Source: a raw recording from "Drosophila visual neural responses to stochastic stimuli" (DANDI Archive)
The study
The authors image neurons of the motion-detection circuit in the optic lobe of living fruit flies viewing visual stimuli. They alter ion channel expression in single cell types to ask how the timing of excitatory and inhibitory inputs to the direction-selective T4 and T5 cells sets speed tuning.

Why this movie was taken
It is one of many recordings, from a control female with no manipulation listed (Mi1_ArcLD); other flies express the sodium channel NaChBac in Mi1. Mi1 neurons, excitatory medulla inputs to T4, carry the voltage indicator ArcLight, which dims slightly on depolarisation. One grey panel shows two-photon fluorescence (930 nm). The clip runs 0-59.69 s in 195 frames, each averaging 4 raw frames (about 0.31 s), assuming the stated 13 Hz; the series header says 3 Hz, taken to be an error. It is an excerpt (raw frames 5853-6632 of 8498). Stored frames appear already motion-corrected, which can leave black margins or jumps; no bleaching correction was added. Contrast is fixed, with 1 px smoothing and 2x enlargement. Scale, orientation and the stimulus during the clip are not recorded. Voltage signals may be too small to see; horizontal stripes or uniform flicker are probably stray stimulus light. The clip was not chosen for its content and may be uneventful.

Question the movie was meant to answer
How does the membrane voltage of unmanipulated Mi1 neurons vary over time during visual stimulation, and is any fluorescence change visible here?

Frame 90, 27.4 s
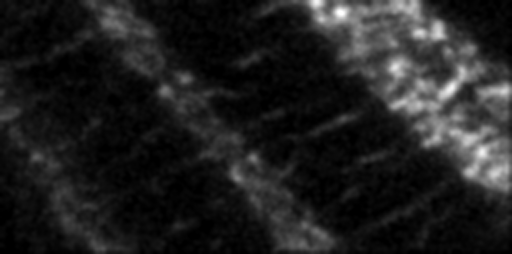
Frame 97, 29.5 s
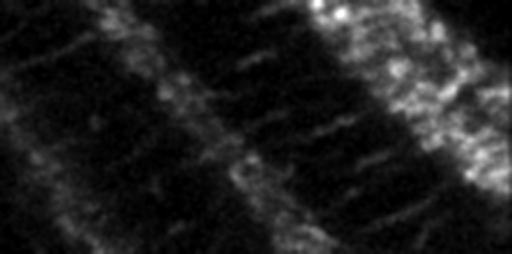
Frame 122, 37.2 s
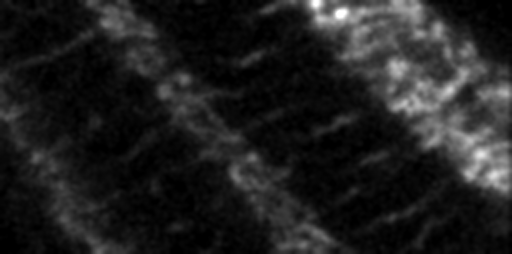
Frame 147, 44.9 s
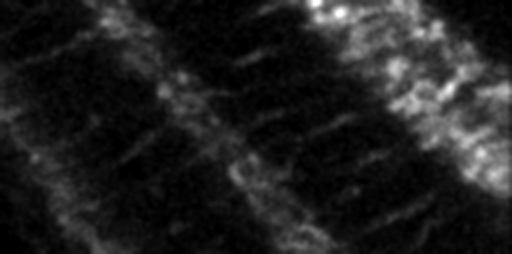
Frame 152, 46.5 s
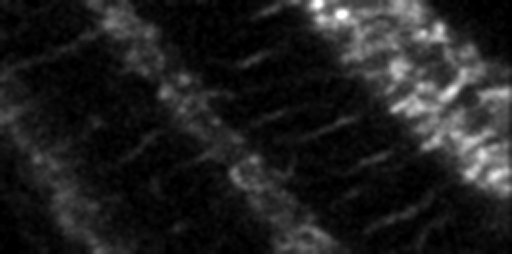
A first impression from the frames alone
A second Mi1 arbor dims by a third and recovers over about 20 s with its outline preserved. Seen: from about 27.4 s the patch falls to about 33% below start near 37-40 s and is back by about 49 s. The paired bright spots are plainly weaker at 33.8-40.9 s and bright again by 44.3 s. The brightest membranes lose about a third, the dimmest pixels about 15%, and neighbours about 6%. Known: bleached indicator would not recover like this. Inferred: reversible quenching or voltage change in the labelled membrane, or a local optical effect. A constant background offset could produce the unequal bright and dim losses, so they do not rule out shading. Recovery continued smoothly through the movement at 45.8 s, so it is separate from fast motion.

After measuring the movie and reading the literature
One column's branches dim slowly, then recover
In one of six fly recordings, a patch the size of one visual column, probably the outer branches of a single Mi1 neuron, lost about a third of its indicator light over roughly ten seconds and then recovered, while bright branches a few pixels away did not change; the cause is untested.

The decisive tests, a z-stack, a second colour and a pH-only reporter, cannot be run on this file, so the cause is untested. What is seen is one event in one of six movies.

Mi1 neurons cross the fly medulla as parallel columns, one per point of visual space. In this control fly, a patch about one column wide in the bright outer layer darkens from frame 90, reaches -29% on average (-34% in the core) near 38 s, has a width of 14.5 s at half depth, and ends about 8% above its start while its surroundings end slightly below theirs. The first reader's observation is confirmed; the overshoot is added.

It exceeds what the layer does elsewhere: the same mask at 34 other positions never dips and recovers by more than 7.4%, against 27.7% here. Three bright spots inside lose 27-35%, while one four pixels outside loses 2%. The picture keeps its structure and no patch pixel brightens. Axon brightness, a rough focus gauge, is flat at the minimum.

Results against this reading: the patch correlates at -0.45 with how well its surroundings match the mean image; a finely detailed shadow fits as well as overlapping undimmed cells; the probable axon does not dim; and no single cell could be demixed. A local focus change or shadow therefore keeps about a quarter of the probability.

An earlier dip in a middle-layer patch, an inner-layer patch and the axon between them resembles a second cellular event. The axon falls to 0.71 against 0.91-1.03 in ten others, but some of those also dip near frame 90, and one of many moved masks nearly equals the middle-layer dip. It supports the reading and is not counted as a repeat.

Averaging four raw frames cannot create a change lasting 14 s, and contrast is fixed. The one-pixel smoothing softens the edges. The source was already motion-corrected and its raw planes are not available. The clip is about 60 s of a recording some 11 times longer, so recurrence is unknown. Five other movies show nothing comparable.

ArcLight loses 30-40% per 100 mV, so voltage alone would need an extreme sustained change. Its fluorophore has a pKa near 7.1, and fly terminals acidify during firing (PMC4282566), the nearest known result opened. Acidification, perhaps with depolarisation, leads at about 40%, by inference only. Left as new is the duration, size and single-column confinement in adult medulla. The source paper could not be read; the record does not mention it. Ten searches found no match.

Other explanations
1. Local focus change: about 14%. For: no z-stack; r=-0.45 with surround similarity. Against: r=0.983 with the reference, no pixel brightens, neighbours 4-11 px away steady, axon focus proxy flat at the minimum.
2. Shadow from above: about 10%. For: an elongated field explains much of the loss, and a fine-grained one fits fully. Against: sharp edge, loss in discrete neurites.
3. Reversible dark state of the indicator: about 15%, counted within the 70%. Against: the scan exposes neighbours equally. PMC5584994 reports single-exponential one-photon bleaching for ArcLight and partial recovery of ASAP probes.
4. Irreversible bleaching: under 1%; it recovers and overshoots.
5. Stray light, scaling, saturation: under 2%. Fixed contrast, 21-43 saturated px per sampled frame.
6. One slow wave M5 -> M10 -> M1 in one cell: about 10%. Minima at frames 87, 93, 124-127, but tracing misses by about a column and the linking axon does not dim.

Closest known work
Nearest opened: PMC4282566 (passages): fly larval motor terminals acidify about 0.1 pH unit during 80 Hz stimulation and a pH dye dims about 9-11% and recovers. Same: reversible dimming of a pH-sensitive signal in fly terminals. Left as new: apparently spontaneous (stimulus unknown), adult medulla, one column-wide arbor, about 14 s, one third of the light.
- PMC4242678 (opened): ArcLight fluorophore pKa about 7.1; its voltage signal is not simply pH.
- PMC3842285 (opened): ArcLight -30 to -40% per 100 mV; same size, 300 ms steps.
- PMC11452489 (opened): ArcLightD transients in cultured neurons, median half-width 148 ms.
- PMC4429559 (opened): slow ArcLight brightening in mouse bulb attributed to intrinsic signals; widefield.
- PMC3236231 (opened): K+ surges in fly brain under ouabain or anoxia; not single-cell.
- PMC5584994 (opened): bleaching and recovery of voltage indicators.
- PMC9884108 (opened): locally confined activity in non-spiking fly antennal-lobe neurons.

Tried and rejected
- My first draft said the other ten axons stayed within +/-15%; wrong. Their smoothed minima reach 0.70-0.89 at various times, several near frame 90. The earlier event is now supporting evidence only.
- My first draft treated the offset fit as strong evidence against a shadow; a fine-grained gain field removes much of that force.
- Single travelling wave: not claimed.
- NMF demixing: failed twice, discarded.
- A minimum-only detector flagged slow drifts in other movies; requiring fall and recovery removed them.
- Region at (376,99), a check: small and dim at the start; not counted.

